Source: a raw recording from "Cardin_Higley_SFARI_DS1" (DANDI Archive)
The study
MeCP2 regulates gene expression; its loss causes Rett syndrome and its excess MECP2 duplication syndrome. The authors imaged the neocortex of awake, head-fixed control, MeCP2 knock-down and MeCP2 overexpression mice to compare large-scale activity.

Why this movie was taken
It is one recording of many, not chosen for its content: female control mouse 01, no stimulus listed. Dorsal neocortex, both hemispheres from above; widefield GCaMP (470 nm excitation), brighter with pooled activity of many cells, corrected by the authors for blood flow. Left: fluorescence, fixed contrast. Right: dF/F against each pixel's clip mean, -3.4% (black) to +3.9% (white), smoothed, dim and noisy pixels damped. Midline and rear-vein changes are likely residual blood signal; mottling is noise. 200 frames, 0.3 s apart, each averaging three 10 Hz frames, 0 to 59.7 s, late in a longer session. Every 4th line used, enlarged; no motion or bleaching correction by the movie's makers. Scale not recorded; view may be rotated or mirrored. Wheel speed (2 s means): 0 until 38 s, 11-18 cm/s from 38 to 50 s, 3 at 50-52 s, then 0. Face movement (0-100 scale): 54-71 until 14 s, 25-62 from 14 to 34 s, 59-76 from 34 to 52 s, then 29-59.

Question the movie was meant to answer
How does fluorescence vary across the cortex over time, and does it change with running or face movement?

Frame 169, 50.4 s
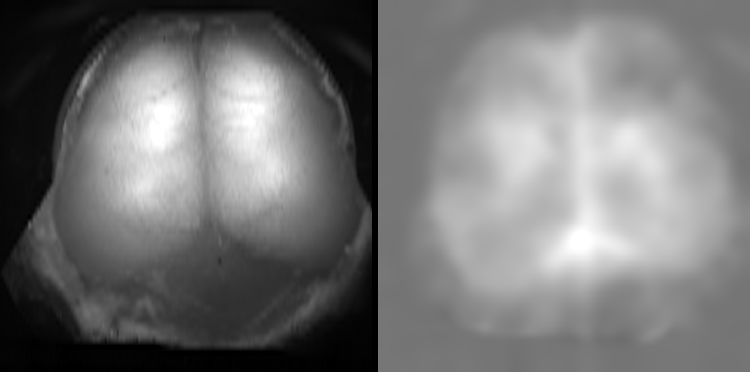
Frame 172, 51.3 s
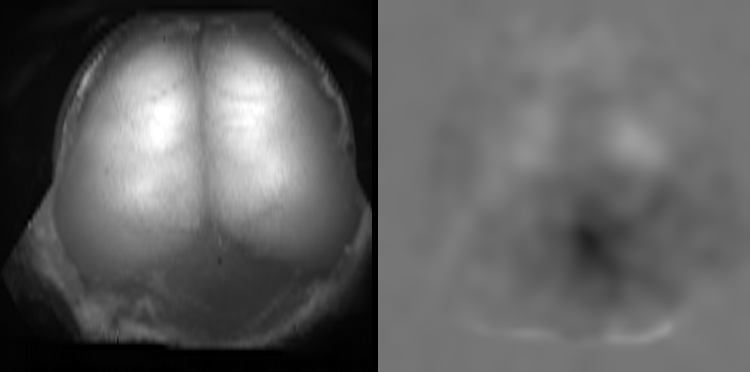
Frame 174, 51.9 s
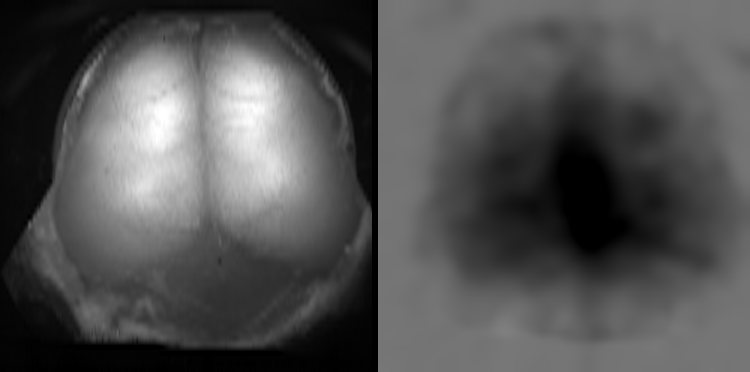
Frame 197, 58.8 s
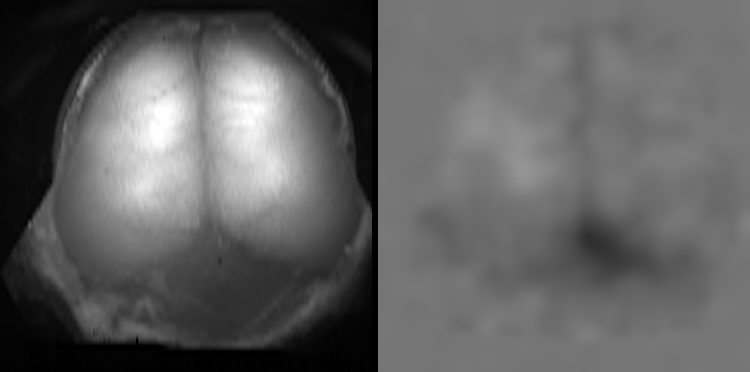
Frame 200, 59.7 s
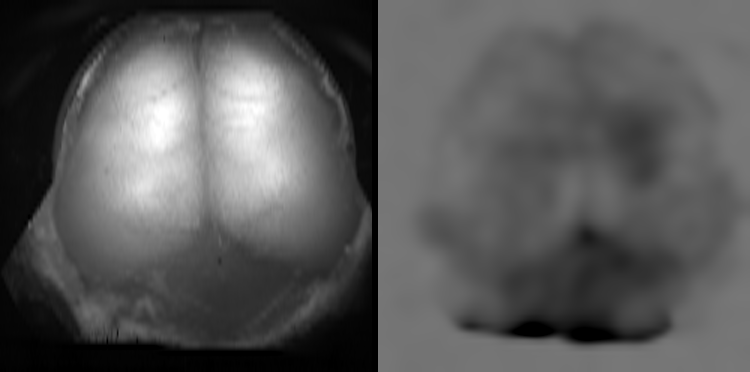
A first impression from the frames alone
Post-run undershoot has the shape of the run response and lasts longest on the side that led. At 52.8 s two discrete patches are the lowest cortex, at about the sites most active at 40.8 s. The low later becomes one-sided: at 57.9 and 59.7 s the patch that led the run is still distinctly dark, while its partner is near its surroundings or, at 58.8 s, slightly above average. This goes beyond the noted paired dip, because both the site and the persistence seem to follow prior activation. Inference: use-dependent adaptation or local inhibition, or delayed blood flow in recently active tissue that the correction missed. A vascular origin at the midline alone would not easily produce a patch on one side. The clip-mean baseline includes the run, so absolute depth is exaggerated, but the late left-right difference is harder to explain that way.

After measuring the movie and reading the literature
Cortex dips after running; lasting one-sidedness is unproven
When this mouse stopped running, its cortex, including the two limb-like spots that had been brightest, went darker than before the run for several seconds (2 of 5 usable stops, both from this mouse), but the harder-working side stayed darker at 6-8 s beyond its resting range after only 1 of 4 stops.

The tests that would settle cause (blood-reference channel, GFP controls, spikes, many bouts) cannot be run here. The one that could, repetition across stops, went against the claim: the leading side was lower beyond its resting range 6-8 s after stopping in 1 of 4 stops.

Two patches, probably limb sensorimotor cortex, brightened most while this mouse ran. The first reader saw them become the darkest cortex afterwards and thought the patch that led stayed dark longest, through adaptation or delayed blood flow.

The first half holds in this movie. Against pre-run rest both patches fell to about -2.6%, below any same-length rest window and below their surroundings. At 52.8 s the lows sit within about 10 displayed pixels of the run peaks. Over usable stops, both patches fell below rest range in 2 of 5, both from this mouse.

The second half does not hold as stated. Right had led by 0.67%, yet both sides fell equally. The gap flickered: present near 55 s, absent at 56.4-56.7 s, back from about 58 s. It reached -0.47% in the last 2.4 s, while right itself was within its rest range; at 58.8 s both patches were above rest. A similar right-low dip occurred before the run. The clip ends there, so duration is unknown.

Some measurements favour a local effect. The late gap is below all 14 rest blocks, the patch pair is third lowest of 133 mirrored pairs, and right spent more frames below half-trough. A residual of -0.26 to -0.30% survives regression on the left patch and surroundings. But across those pairs, run lead does not predict the late gap (r = 0.00), and 35 of 133 are equally beyond their own rest range.

The dip's shape also shifts. Early it resembles both the run map and the rest fluctuation map; later only the rest map explains it. In this mouse's other run end, right led too, but left fell first and right was not lower afterwards.

Most likely a bilateral fall, part loss of movement drive and part uncorrected blood signal, was followed by uneven recovery. This cause is inferred: the rear vein stayed dark, and GFP work shows blood signal can mimic such changes.

The nearest opened paper describes depolarisation then hyperpolarisation in limb motor cortex with running; another reports calcium decreases after motorised stops, though not spontaneous ones. What is left as new is small: a calcium dip at limb-like sites after two run ends in one mouse. No source paper was found.

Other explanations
1. Use-dependent adaptation or local inhibition, stronger on the leading side, about 12%. For: early lows on run peaks; late R residual; patch pair third lowest of 133, R longer below half-trough. Against: equal early depth despite greater R response; near-equality at 56.4-56.7 s; 1 of 4 stops; r = 0.00 between lead and late gap over pairs. In rec_16170804 R led by about 0.75 and L fell first (R-L +0.69 in the first 1.5 s, then +0.03, +0.10, +0.05). Weak hints in its favour: rec_16170874's 48.6 s stop, R-L -0.23 at 3-5.8 s, just inside its short rest range (-0.24), then +0.12; rec_16170836's 24 s stop, where L led slightly, L is lower by 0.19 at 3-5.8 s but higher by 0.23 at 5.8-8 s, both within rest range.

2. Residual delayed blood-volume change as the main cause, including the one-sided part, about 25%. For: rear vein -3.3 in the last window, leaning right; GFP controls show movement-linked occlusion (PMC12119086). Against: the gap changes within about 1 s, which seems fast for blood alone (inference); adding vein signal to the regression leaves the residual. Untested without the reference channel.

3. Clip-mean baseline alone: rejected after re-referencing, though it deepens the displayed dark R patch. 4. Motion or display clipping: not supported as causes.

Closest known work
Nearest: PMC5883328 (passages opened), widefield voltage imaging with running; limb motor cortex (Mlimb), auditory cortex and V1 have biphasic filters, depolarisation then hyperpolarisation. Same: limb-area rise then fall tied to running. Differs: voltage not calcium, filters from running onset dynamics, and no side-specific persistence in the passages read.

PMC10120783 (passages opened), widefield calcium: S1 most active in steady walk; large decreases in the 3 s after motorised stops, but anterior M2 rises after spontaneous stops. Same: calcium, post-stop window, falls below rest. Differs: our wheel running was presumably self-paced, yet falls; their connectivity analysis did not compare hemispheres.

PMC12119086 (passages opened): GFP shows movement-linked blood signal of about 1%; a confound. PMC11931294 (passages opened): locomotion-linked haemoglobin decrease in draining veins. PMC11785022 (passages opened): blood-volume undershoot after whisker stimulation.

Left as new: only a calcium dip at limb-like sites after running in 2 stops of one mouse. Side-specific persistence was not found in print, and is not established here.

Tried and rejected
Clip-mean baseline as sole cause. Display clipping: left panel agrees, but both panels come from the same recording, so this is not an independent control. Motion. Patch placement. Undershoot as a copy of the run map: fits early, fails later. Gain difference: at rest R-L rises with mean level (slope about 0.2), so some R-low is expected; it does not remove the late residual. Lead predicts late gap across cortex: r = 0.00.

Projection, averaging, excerpting: widefield pools depth and scattered light, so a patch may include neighbours and vessels; 3-frame averaging, line skipping and 5 px smoothing blur but should not create a left-right gap (inference). Excerpting matters most: the clip stops 8 s after the run, so the gap may be a passing fluctuation cut off at its largest.

Not run: regression over many bouts, haemodynamic channel, GFP, spikes.

